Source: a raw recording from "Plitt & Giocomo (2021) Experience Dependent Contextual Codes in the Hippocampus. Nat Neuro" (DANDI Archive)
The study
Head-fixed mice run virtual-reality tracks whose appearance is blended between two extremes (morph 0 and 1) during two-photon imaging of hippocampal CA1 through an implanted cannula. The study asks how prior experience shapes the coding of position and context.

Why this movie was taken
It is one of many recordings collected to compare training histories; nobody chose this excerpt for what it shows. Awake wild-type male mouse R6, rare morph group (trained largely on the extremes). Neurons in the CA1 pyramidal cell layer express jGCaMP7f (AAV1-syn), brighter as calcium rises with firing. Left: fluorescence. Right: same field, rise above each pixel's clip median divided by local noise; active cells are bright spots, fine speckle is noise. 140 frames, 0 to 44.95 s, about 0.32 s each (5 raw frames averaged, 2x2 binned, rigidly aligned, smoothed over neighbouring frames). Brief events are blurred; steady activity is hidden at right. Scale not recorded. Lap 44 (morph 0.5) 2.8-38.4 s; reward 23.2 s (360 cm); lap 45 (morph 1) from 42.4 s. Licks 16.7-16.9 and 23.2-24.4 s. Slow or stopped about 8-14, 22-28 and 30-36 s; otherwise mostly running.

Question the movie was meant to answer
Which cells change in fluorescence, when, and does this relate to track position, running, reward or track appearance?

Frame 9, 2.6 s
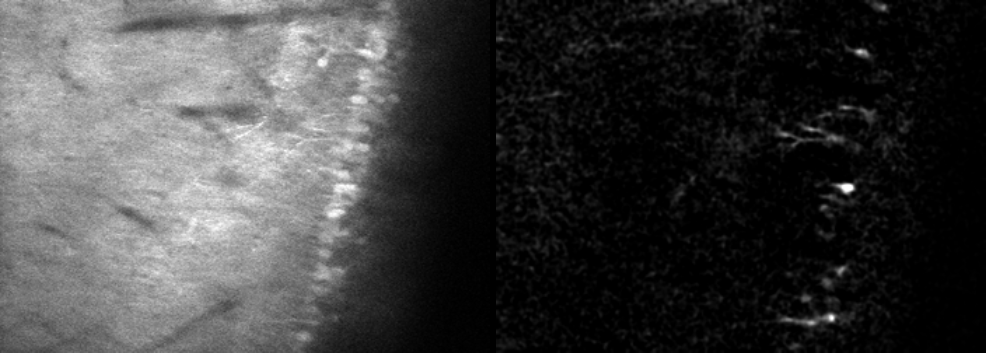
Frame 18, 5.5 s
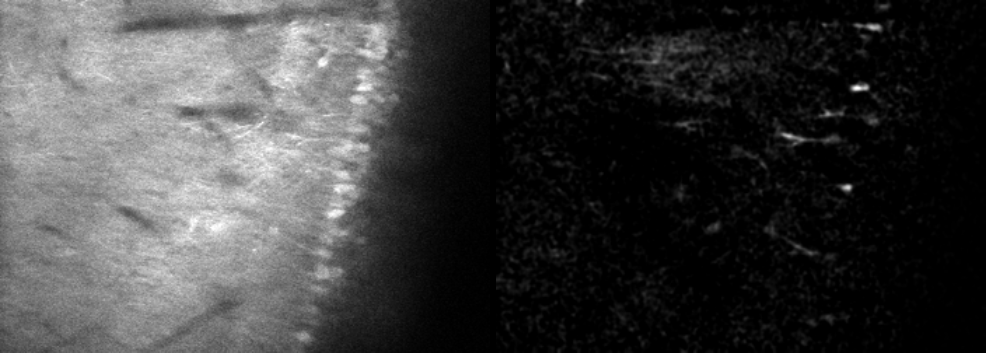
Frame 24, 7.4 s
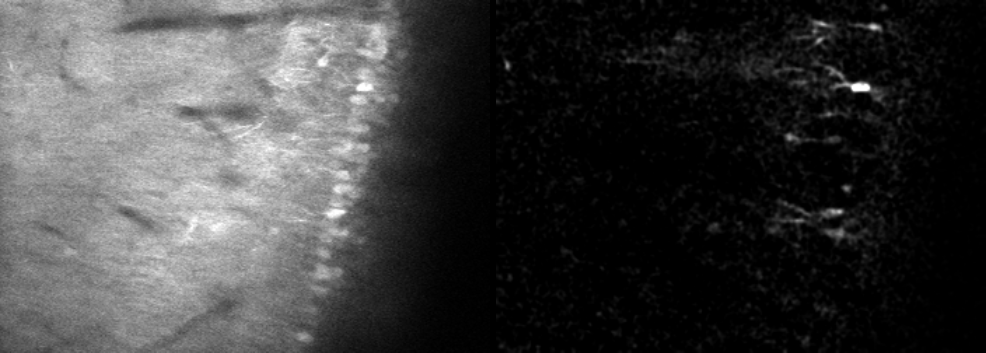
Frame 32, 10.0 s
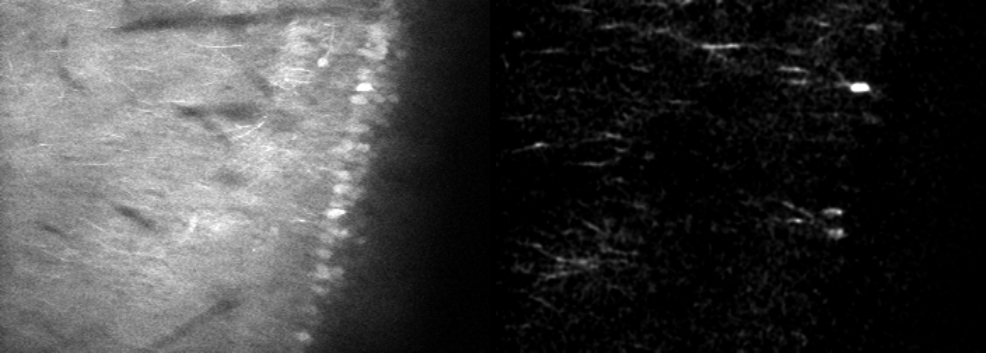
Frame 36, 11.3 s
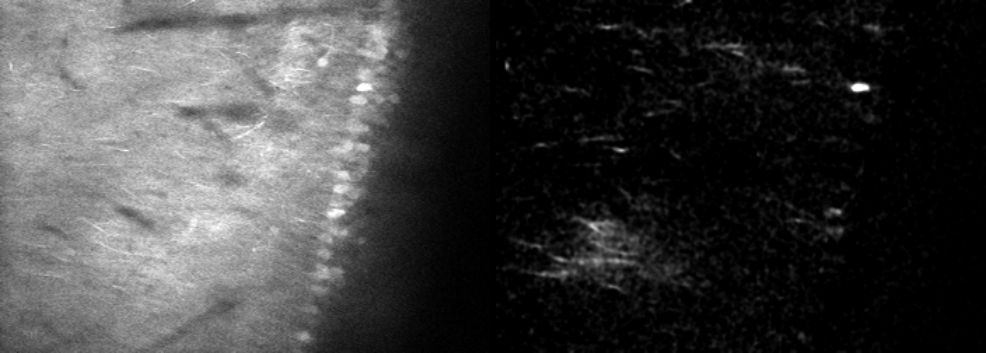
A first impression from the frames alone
A few deep neuropil elements return at the same lap phase while the mouse is running. The notes link deep neuropil activity mainly to slowing. In the close-ups, a faint oblique process is present at 2.3-5.5 s and reappears with matching position and slant at 42.4-45.0 s. A small spot nearer the band at 4.9 s reappears in the same place at 43.7 s. Both occur close to the start of a lap, during running. Some deep dendrites or axons may therefore belong to the same lap-start sequence as the somata, as a second population distinct from the stop-related one. The signals are weak and only two laps are available.

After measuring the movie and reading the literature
Deep hippocampal process tracks running, not lap start
In one mouse running a virtual track, a faint slanted process deep in the hippocampal tissue brightened at the start of two laps, but it also brightened in both other bouts of running in the clip, so it seems to follow running over a few seconds rather than the start of a lap.

What cannot be tested comes first: one process, one clip, two lap starts and four running bouts. There is no depth data, no parent cell, and the two other recordings of this mouse show a different, flat field. Running as a cause, and the cell type, are therefore untested.

The recurrence is real. The oblique process lies at the same place and slant at 2 of 2 lap starts, with patch r=0.80 (0 of 450 grid patches reach it) and 0.85 with separate baselines. One small spot also returns, more weakly.

The lap-start reading fails. A template built only from lap 45 finds the process in 4 of 4 running bouts: in 7 of 7 lap-start seconds, but also in 23 of 38 other seconds. It is found in 22 of 25 seconds at 15 cm/s or more and in 8 of 20 slower ones. At 20-23 s, far down the track, it reaches 0.80 of its lap-start amplitude, when the one lap-start soma and one dendrite that I used as positive controls are absent. Over the clip it correlates with both at 0.74, which is in favour of the first reader's idea. The spot and a third spot are also partly active mid-lap.

A leaky average of speed describes the trace better: R2 0.72-0.73 against at most 0.49 for lap start. Trained on one half and tested on the other, speed (tau 2 s) gives 0.66 and 0.52, lap start 0.27 and -0.19. Outside the lap starts r is still 0.66, and 0.05% of 1,886 random deep regions do as well. The fit is imperfect: 20-23 s is stronger, and the bout at about 28-31 s weaker, than speed predicts, and tau was chosen after seeing the trace.

Could processing produce it? The 5-frame averaging and 1-2-1 smoothing blur time by under about a second; they cannot make a fixed slanted shape or a return 17 s later. The result uses the left panel, so median subtraction is not its source; the right panel's clipping at the median explains why the mid-lap return was missed. The 45 s excerpt does matter, since it makes lap start and fast running nearly the same thing. A single plane cannot exclude movement in depth: distant texture and residual vertical shift follow the process at about 0.7, and motion terms alone give R2 0.58. In-plane shift is far too small (655 against 46,261 units), and the proxies part from the process at 0-1.6 s and 20-23 s.

The source paper could not be opened; the record is silent. The nearest opened paper, PMC6428725, already reports CA1 interneuron dendrites brighter during locomotion. Nothing new is established beyond one unidentified process. A running-related neurite is most likely, with axial motion as the main rival.

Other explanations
1) Axial tissue motion during running bringing a steadily bright structure into the plane (about 22%). It predicts the same association with running, and no depth data exist to exclude it. For: a texture component from dark structures far away correlates 0.71 with the process in size, residual vertical shift -0.67; motion terms alone give R2 0.58 and the texture component 0.50. Against: in-plane shift predicts a swing of 655 units against 46,261; the process is low at 0-1.6 s though vertical shift (-0.116 px) exceeds that at 2.3-5.5 s, and high at 20-23 s with the texture component negative.
2) A neurite with several place fields, early track and about 311-360 cm or reward approach (about 8%). For: 20-23 s is stronger than speed predicts. Against: signal also in the 28-31 s bout and between laps at 39-42 s. One full lap, so not testable.
3) Member of the lap-start sequence (about 4%). For: r=0.74 with soma (353,188) and dendrite (290,135) over the clip; 2 of 2 lap starts. Against: 23 of 38 non-lap-start bins show it, it returns at 20-23 s without those two, no parent traced.
4) Chance or noise (about 1%): against, checks.

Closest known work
PMC6428725 (opened, passages read), the nearest: two-photon calcium in dendrites of CA1 oriens/alveus interneurons on a treadmill; dendritic signals are larger during locomotion and are cross-correlated with speed. Same: a CA1 process brighter during running. Differs: those dendrites were traced to interneuron somata, with no virtual track; here cell type and parent are unknown. Left as new: nothing established; one unidentified process.
PMC9249394 (opened, passages read): side-on imaging of CA1 with place cells and speed cells (9.4% of CA1 cells). Same: side-on view with speed-related cells. Differs: functional data are from cells; its dendrite work is structural.
PMC8196201 (not opened, abstract opening only): place-tuned glutamate input to dendrites of CA1 place cells. Differs: glutamate sensor and place cells.
PMC10808551 (not opened, abstract opening only): hippocampal parvalbumin interneurons rise with running speed in virtual tracks; not separate processes.

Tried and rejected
My first draft said the run at about 28 s gave almost nothing (28-30 s window amplitude 0.13); 1-s bins show a delayed weak return of 0.27-0.41 at 29-31 s, so that was corrected. Right-panel traces showed no clear mid-lap return because clipping at the median and neuropil hide it; the left-panel template reveals it. An early analysis shared one baseline between epochs; repeated with separate ones. The patch null in a check includes patches overlapping the process, so its 99th percentile (0.80-0.82) is not usable; a check uses positions more than 45 px away. In a check bins inside 12.6-15 and 34.2-37 s share the baseline with themselves, and control positions are not independent, so percentiles are descriptive. A circular-shift test of speed is not relied on, since shifts are dependent. Simple vessel contrast and patch registration were too coarse for focus. A spot at (276,178) begins at about 32 s and is a different element. A check failed on an import.

